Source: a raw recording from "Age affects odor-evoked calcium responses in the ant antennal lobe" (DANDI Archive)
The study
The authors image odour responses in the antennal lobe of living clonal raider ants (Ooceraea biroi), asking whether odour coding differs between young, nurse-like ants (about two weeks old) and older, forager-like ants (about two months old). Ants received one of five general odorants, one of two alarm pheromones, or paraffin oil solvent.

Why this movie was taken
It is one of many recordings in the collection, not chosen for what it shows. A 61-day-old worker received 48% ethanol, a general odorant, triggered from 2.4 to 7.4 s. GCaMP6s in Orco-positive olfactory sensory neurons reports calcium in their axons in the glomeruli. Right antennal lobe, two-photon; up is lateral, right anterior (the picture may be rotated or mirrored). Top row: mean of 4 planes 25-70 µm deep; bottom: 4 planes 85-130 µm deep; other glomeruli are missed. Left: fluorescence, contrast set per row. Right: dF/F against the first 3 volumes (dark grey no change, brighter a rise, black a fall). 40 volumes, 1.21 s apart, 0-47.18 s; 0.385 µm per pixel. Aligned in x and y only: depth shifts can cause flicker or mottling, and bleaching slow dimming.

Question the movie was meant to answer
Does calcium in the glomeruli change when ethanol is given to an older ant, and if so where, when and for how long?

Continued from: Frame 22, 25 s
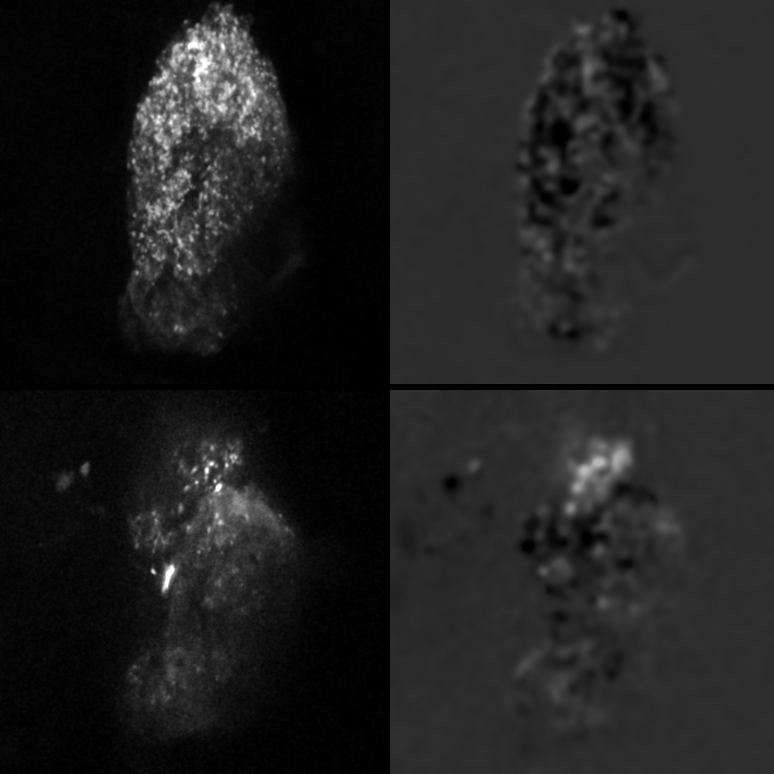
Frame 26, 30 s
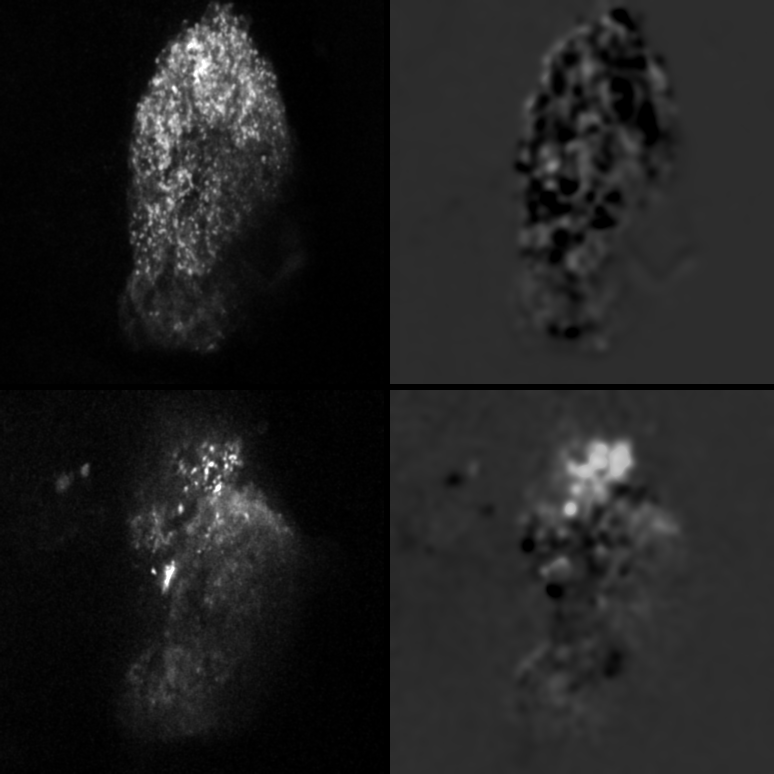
The brain probably rocks in small steps around a displaced position before a larger shift at about 30 s, nearly 23 s after the ethanol trigger ended. The deep lateral axons stay above baseline throughout, but weaken at 27 s, strengthen at 28 s, weaken at 29 s and are brightest at 30 s. Repeated bursts of firing could raise calcium this way, although GCaMP6s would normally smooth out such quick reversals. At 30 s the clump also gains puncta and changes its pattern, and the superficial lobe breaks into its coarsest light and dark fragments, both favouring different axons entering the planes. Pulsing haemolymph or muscle movement could drive this; one volume per 1.2 s is too slow to establish a rhythm.

The two depths now disturb together, as at 20.6 s but unlike 24-25 s, so their coupling varies with the movement. The earlier lateral patch still averages about 8% above baseline at 27-29 s, higher than any other area of its size, so a remnant of the ethanol response probably persists more than 20 s after the trigger. At 30 s it drops to about 6% and the displaced fragments elsewhere reach as high, so it can no longer be told from movement.

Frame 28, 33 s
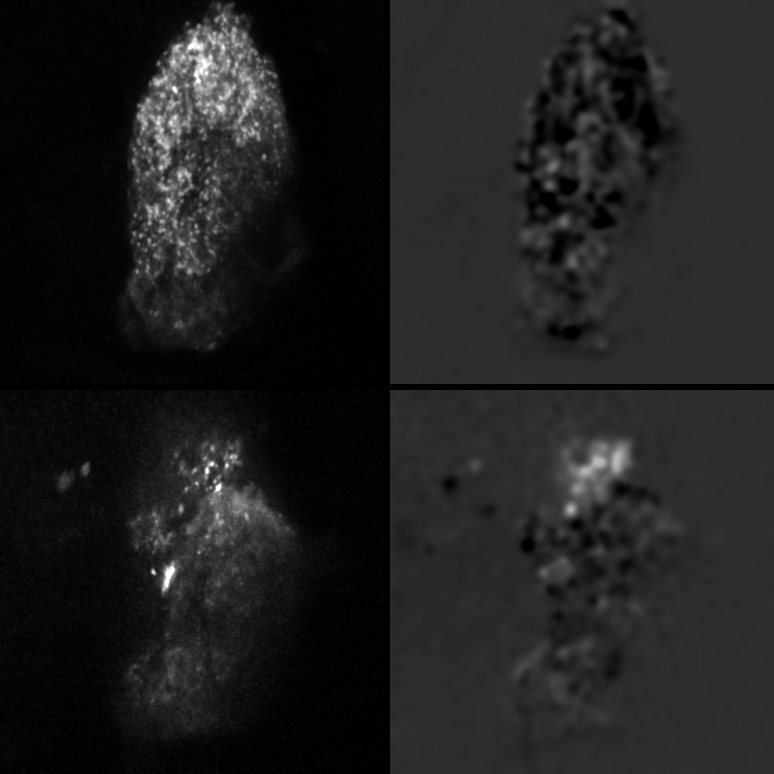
The brain probably holds its displaced position at about 31 s, then relaxes part of the way by 33 s, repeating the hold-and-return sequence of 20.6-23 s. The deep lateral axons stay bright and their raised area broadens slightly, then much of the excess signal drops within one volume. GCaMP6s losing calcium could explain some of that fall, since many of the same puncta remain visible. However, the superficial light and dark fragments soften in the same step, and the faint deep anterior rise also weakens over the interval, which fits movement better.

Many superficial dark fragments keep their positions, so these axons are probably still offset from the baseline planes rather than suppressed. A small rise persists beside the bright deep posterior streak, but that border is where slight displacement would create one. About 25 s after the ethanol trigger ended, no smooth rise is visible at the earlier lateral patch.

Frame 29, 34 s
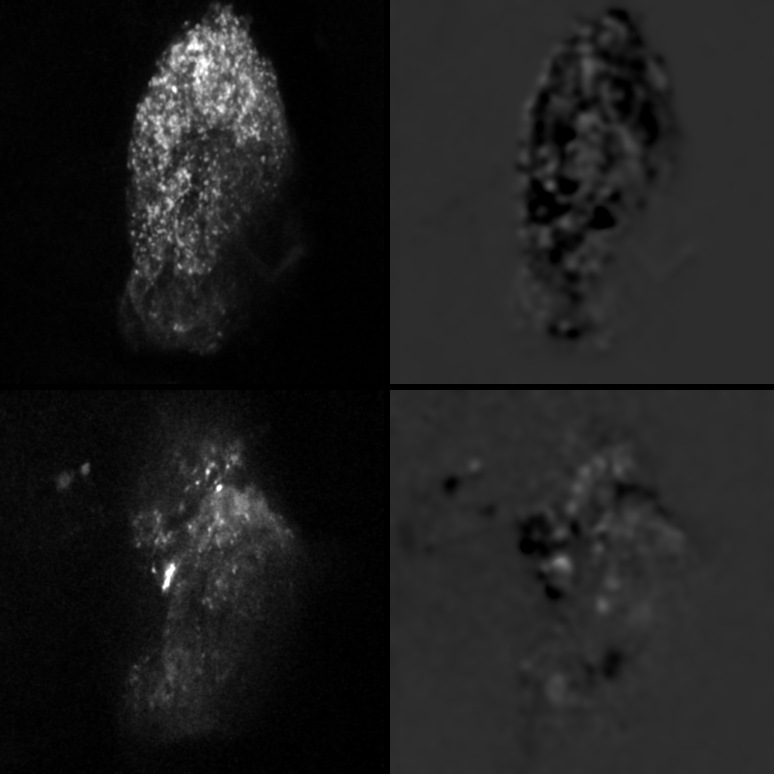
The brain probably continues back towards its baseline depth at about 34 s, more than 26 s after the ethanol trigger ended. Within one volume the deep lateral axons lose most of their remaining excess signal, leaving a faint chain of puncta, and many of the clump's puncta dim or disappear in raw fluorescence. The central deep neuropil does the opposite, changing from dark fragments to a smooth level slightly above baseline. Calcium clearance might explain the lateral fall, but not both changes, so I now give it less weight than at 33 s.

The return is uneven. Axons at the deep posterior edge darken further around a small rise beside the bright streak, and the anterolateral dark rim persists, so the tissue is probably still tilted or deformed. The superficial fragments soften, although dark spots remain posteriorly. The earlier lateral patch is now within about 2% of baseline and shows no smooth rise, but the rest of the superficial lobe averages about 12% below. Its terminals may therefore still hold a little calcium, or may simply be displaced less than their neighbours; either way the ethanol response has become too weak to time.

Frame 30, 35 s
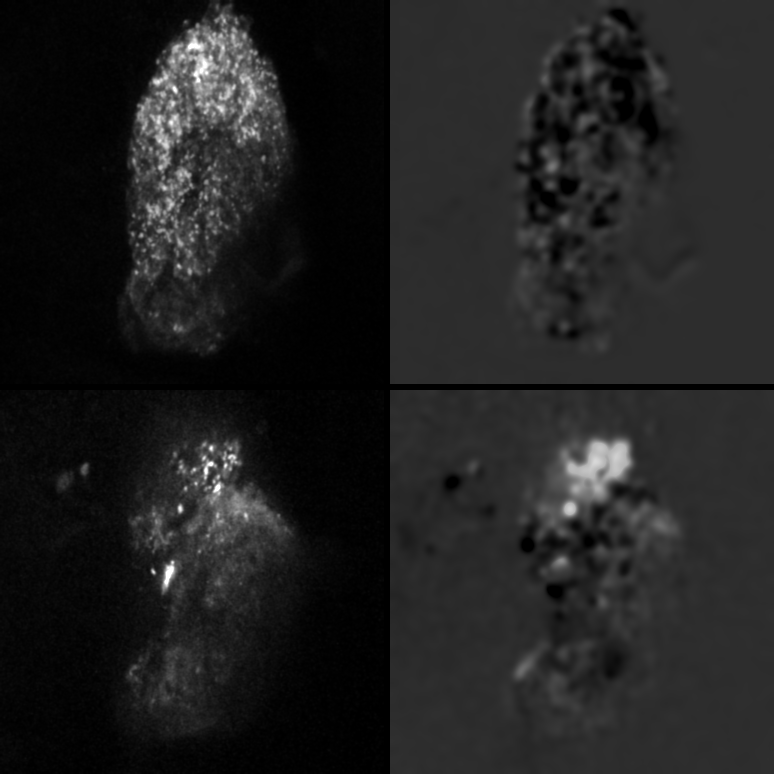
The deep lateral axons probably swing back into the imaged planes at about 35 s, nearly 28 s after the ethanol trigger ended, so the return towards baseline depth at 34 s was only brief. Within one volume the faint chain of puncta becomes a dense, strongly raised cluster, and many separate puncta reappear in raw fluorescence, including an isolated one medial and posterior to the rest. The central deep neuropil reverses too, from smooth and slightly raised to dark fragments. A spontaneous burst could load these axons with calcium this quickly, and I cannot exclude some contribution, but it would not readily explain the neuropil's opposite change.

The superficial axons move away from their resting pattern in the same step. Their largest posterior dark patches shrink, but new bright fragments appear beside them and the lateral neuropil becomes more coarsely broken, so both depths are probably displaced together, as at 30 s. No smooth rise returns at the earlier lateral patch, so I see no renewed ethanol response.

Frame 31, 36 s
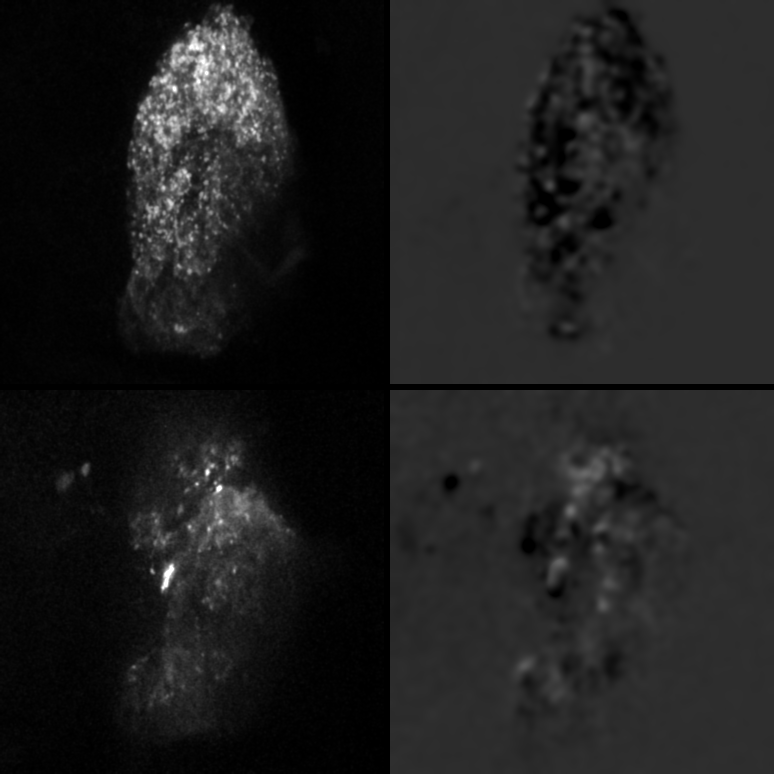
The deep lateral axons probably slip back out of the imaged planes at about 36 s, almost 29 s after the ethanol trigger ended, so the swing seen at 35 s lasted a single volume. The dense raised cluster collapses to a faint, broken ring and chain, and many of its puncta, including the isolated medial-posterior one, dim in raw fluorescence. A burst of firing should leave a longer GCaMP6s tail than this near-complete fall in 1.2 s, which weakens the spontaneous burst I left open at 35 s.

The central deep neuropil again changes in the opposite direction, losing its dark fragments and rising slightly in patches, much as at 34 s. The tissue therefore seems to revisit a similar position, although axons at the deep posterior edge darken again and the anterolateral rim stays dark. The superficial axons also return part of the way, with finer mottling and dark spots persisting posteriorly. The earlier lateral patch lies at baseline, with no smooth rise, while the rest of the superficial lobe averages about 14% below it. As at 34 s, a small calcium remnant is possible there but cannot be separated from uneven displacement.

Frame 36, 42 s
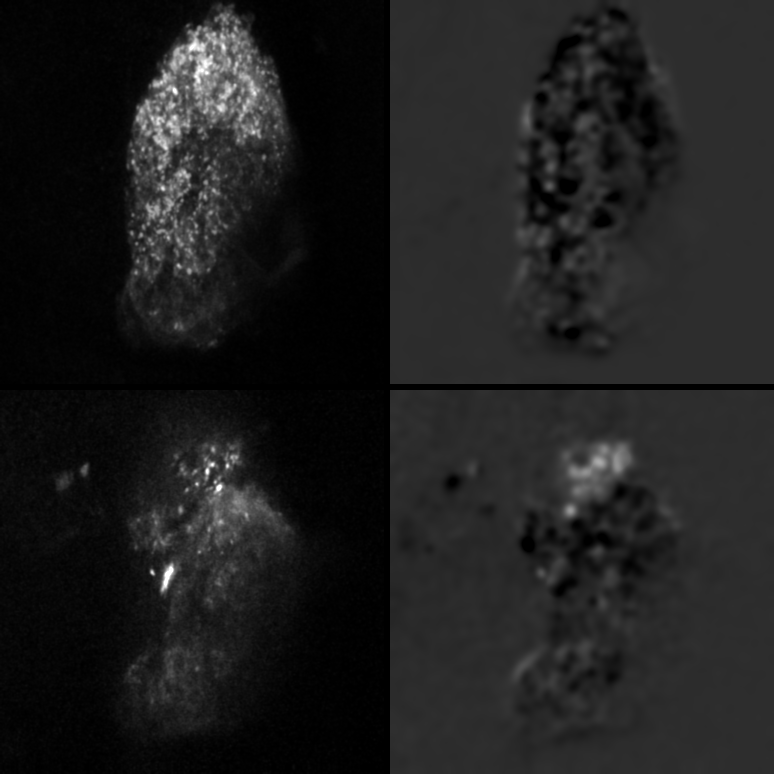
The brain drifts nearly back to its baseline depth and then probably shifts away again, about 34 s after the ethanol trigger ended. The deep lateral axons lose their remaining excess signal by 39 s, when the superficial mottling is also softest, although posterior terminals stay dim. In that calm volume no smooth rise marks the earlier lateral patch, which is better evidence than before that its ethanol response has faded below detection.

At 41 s the lateral clump brightens sharply and its separate puncta return, while much of the neighbouring neuropil stays slightly raised; only at 42 s does that neuropil break into dark fragments, as the superficial axons coarsen. The two changes can therefore come one volume apart, so their opposition, which I relied on at 34-36 s, is weaker evidence against spontaneous firing than I suggested. Tissue deforming in stages would still explain both steps and the returning puncta, but a burst in these axons could contribute.

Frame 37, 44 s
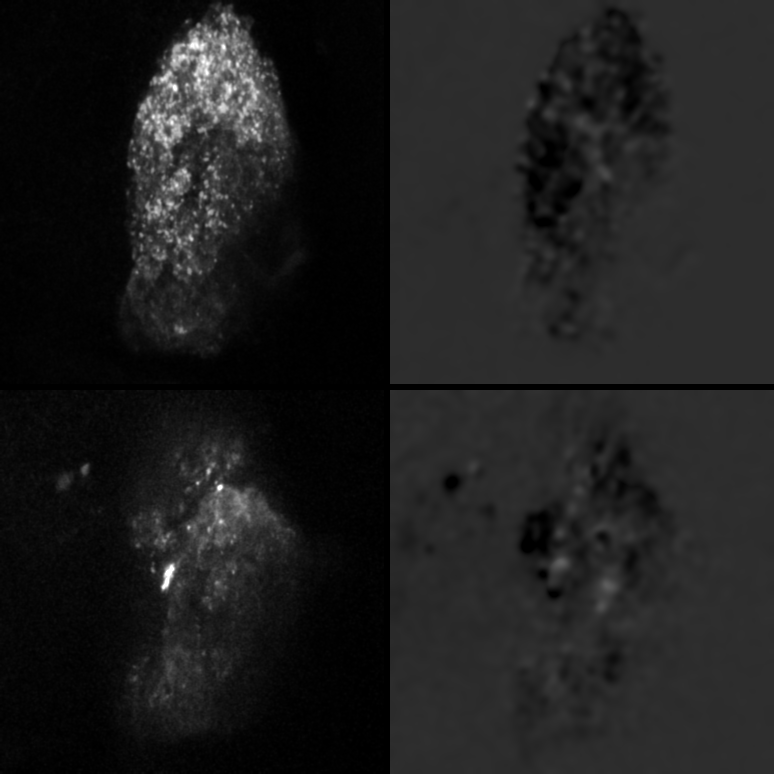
The deep lateral axons probably slip out of the imaged planes again at about 44 s, 36 s after the ethanol trigger ended. Within one volume the strongly raised clump falls to baseline and, in several spots, below it, while its separate puncta dim in raw fluorescence. GCaMP6s losing calcium after a burst would normally decay more slowly and settle at baseline without erasing resting puncta, so this weakens the burst I left open at 42 s, though a small one could still be hidden.

The central deep neuropil loses most of its dark fragments and rises slightly in small patches, as at 34 and 36 s, while axons at the deep posterior edge darken. The superficial fragments soften in the same step, yet the posterior terminals stay dim. The brain therefore seems to swing to another tilted or deformed position, not to its starting one. The earlier lateral patch shows only slightly dark mottling, so no ethanol response is detectable there.

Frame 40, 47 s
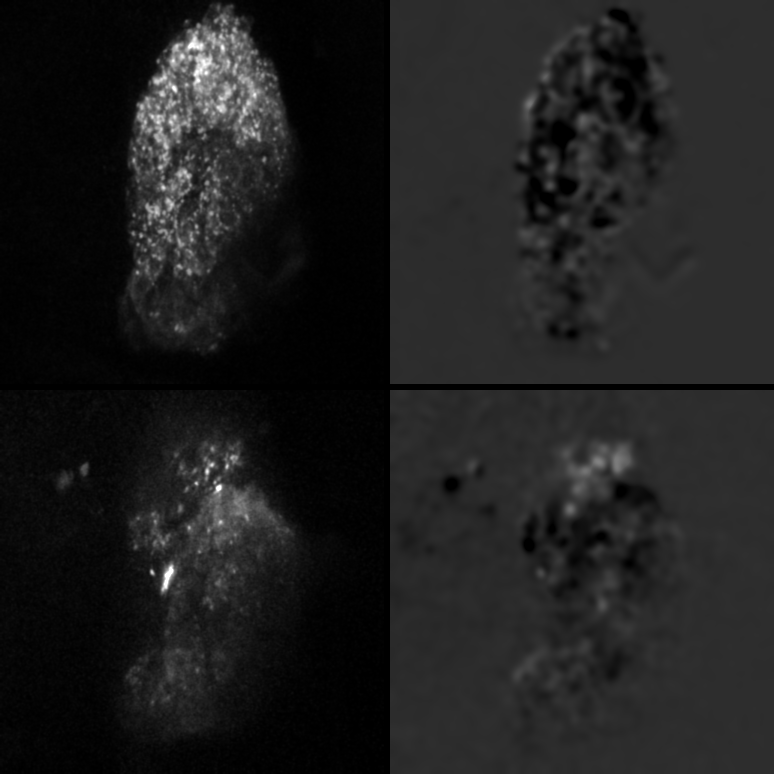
The brain probably rocks to and fro as the recording ends, almost 40 s after the ethanol trigger ended. The deep lateral axons brighten at 45 s, fall to or below baseline at 46 s and brighten again at 47 s, their resting puncta sharpening and fading in step. Successive bursts could raise calcium twice, but GCaMP6s would not readily drop below baseline between them. The medial deep neuropil rises weakly at the same two volumes, so the disturbance reaches well beyond that clump. The central deep neuropil darkens in fragments clearly only at 47 s, whereas the superficial axons coarsen step by step from 45 to 47 s, as if the tissue deforms unevenly.

No smooth rise returns at the earlier lateral patch. The movie's best evidence for an ethanol response therefore remains that one superficial patch: emerging at 5 s, near full strength from 6 to 12 s, halved by about 17 s, probably still slightly raised until about 29 s and not detectable in the calm volume at 39 s. A weaker rise at the superficial medial tip ran alongside it between about 5 and 15 s. Movement leaves the exact end of the response, and any weak responses elsewhere, unresolved.

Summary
Olfactory sensory neurons carry odour signals from the antenna to antennal lobe glomeruli, and GCaMP6s reports calcium in their axons. At 0-2 s the lobe showed no odour response, only small displacement-like fluctuations. After the 2.4 s ethanol trigger, terminals in one lateral superficial patch about 19 by 10 µm, probably a single glomerulus or a few neighbours, gained calcium. Their signal was 11% above baseline at 5 s, 24-29% from 6 to 12 s and 10% at 17 s. It then stayed 8-10% above baseline at most volumes until 29 s while the rest of the superficial lobe fell below baseline, and was not detectable in the calm volume at 39 s. A weaker rise at the superficial medial tip, peaking at 10 s, followed a similar course and is probably a second response. Firing by neurons with ethanol-sensitive receptors probably drove this, with lingering vapour, continued spiking and slow indicator decay prolonging it. The brain probably also shifted and deformed repeatedly, from about 4 s until the end. The deep lateral axons lost and regained resting puncta, often while neighbouring neuropil changed the opposite way, which favours movement over repeated bursts, though bursts are not excluded.

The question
The movie answers mostly yes. Calcium rose in one superficial lateral patch of this 61-day-old ant: the frame at 10 s shows it clearly, against none at 0 s. It appeared about 2.5 s after the trigger, outlasted the trigger's end at 7.4 s, halved by about 17 s and probably persisted weakly until about 29 s. At 23 s, with the superficial axons close to their resting position, no other area of that size was as high. Movement prevents timing the end between 30 and 37 s. In another ethanol recording from this ant the same place rose about half as much, while 3-hexanone did not raise it in the same seconds yet strongly activated deep and medial neuropil; this supports a repeatable, odour-selective response. Weak or inhibitory responses elsewhere cannot be judged, and unimaged glomeruli, or neurons without Orco, could have responded. One ant cannot show an effect of age.

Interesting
1. Fine puncta outside the lobe, on its posterior side, became clearer at 4 s, and that region was brightest at 10 s and back near baseline by 16 s. They may be axon varicosities brought into the planes by an odour-timed movement, or axons gaining calcium. A rise also followed ethanol in this ant's other ethanol recording but not 3-hexanone, so I favour movement only weakly. Solvent trials with a calcium-insensitive label and behaviour video would separate these.

2. The deep lateral axons brightened repeatedly long after the odour, as at 35, 41, 45 and 47 s, and fluctuate similarly in this ant's other recordings. Movement is likelier, but spontaneous bursts could contribute. Faster volumetric imaging with a second, calcium-independent fluorophore, and antennal silencing, would test this.

3. The lateral patch's calcium probably lasted about 20 s beyond the trigger's end, far longer than indicator decay. Continued receptor firing is possible, and fly sensory axons show odour-specific calcium activity after odour offset (PMC5960692), but lingering vapour could suffice; confidence is low. Measuring vapour at the antenna with a photoionisation detector, recording antennal neurons and varying pulse length would distinguish them.

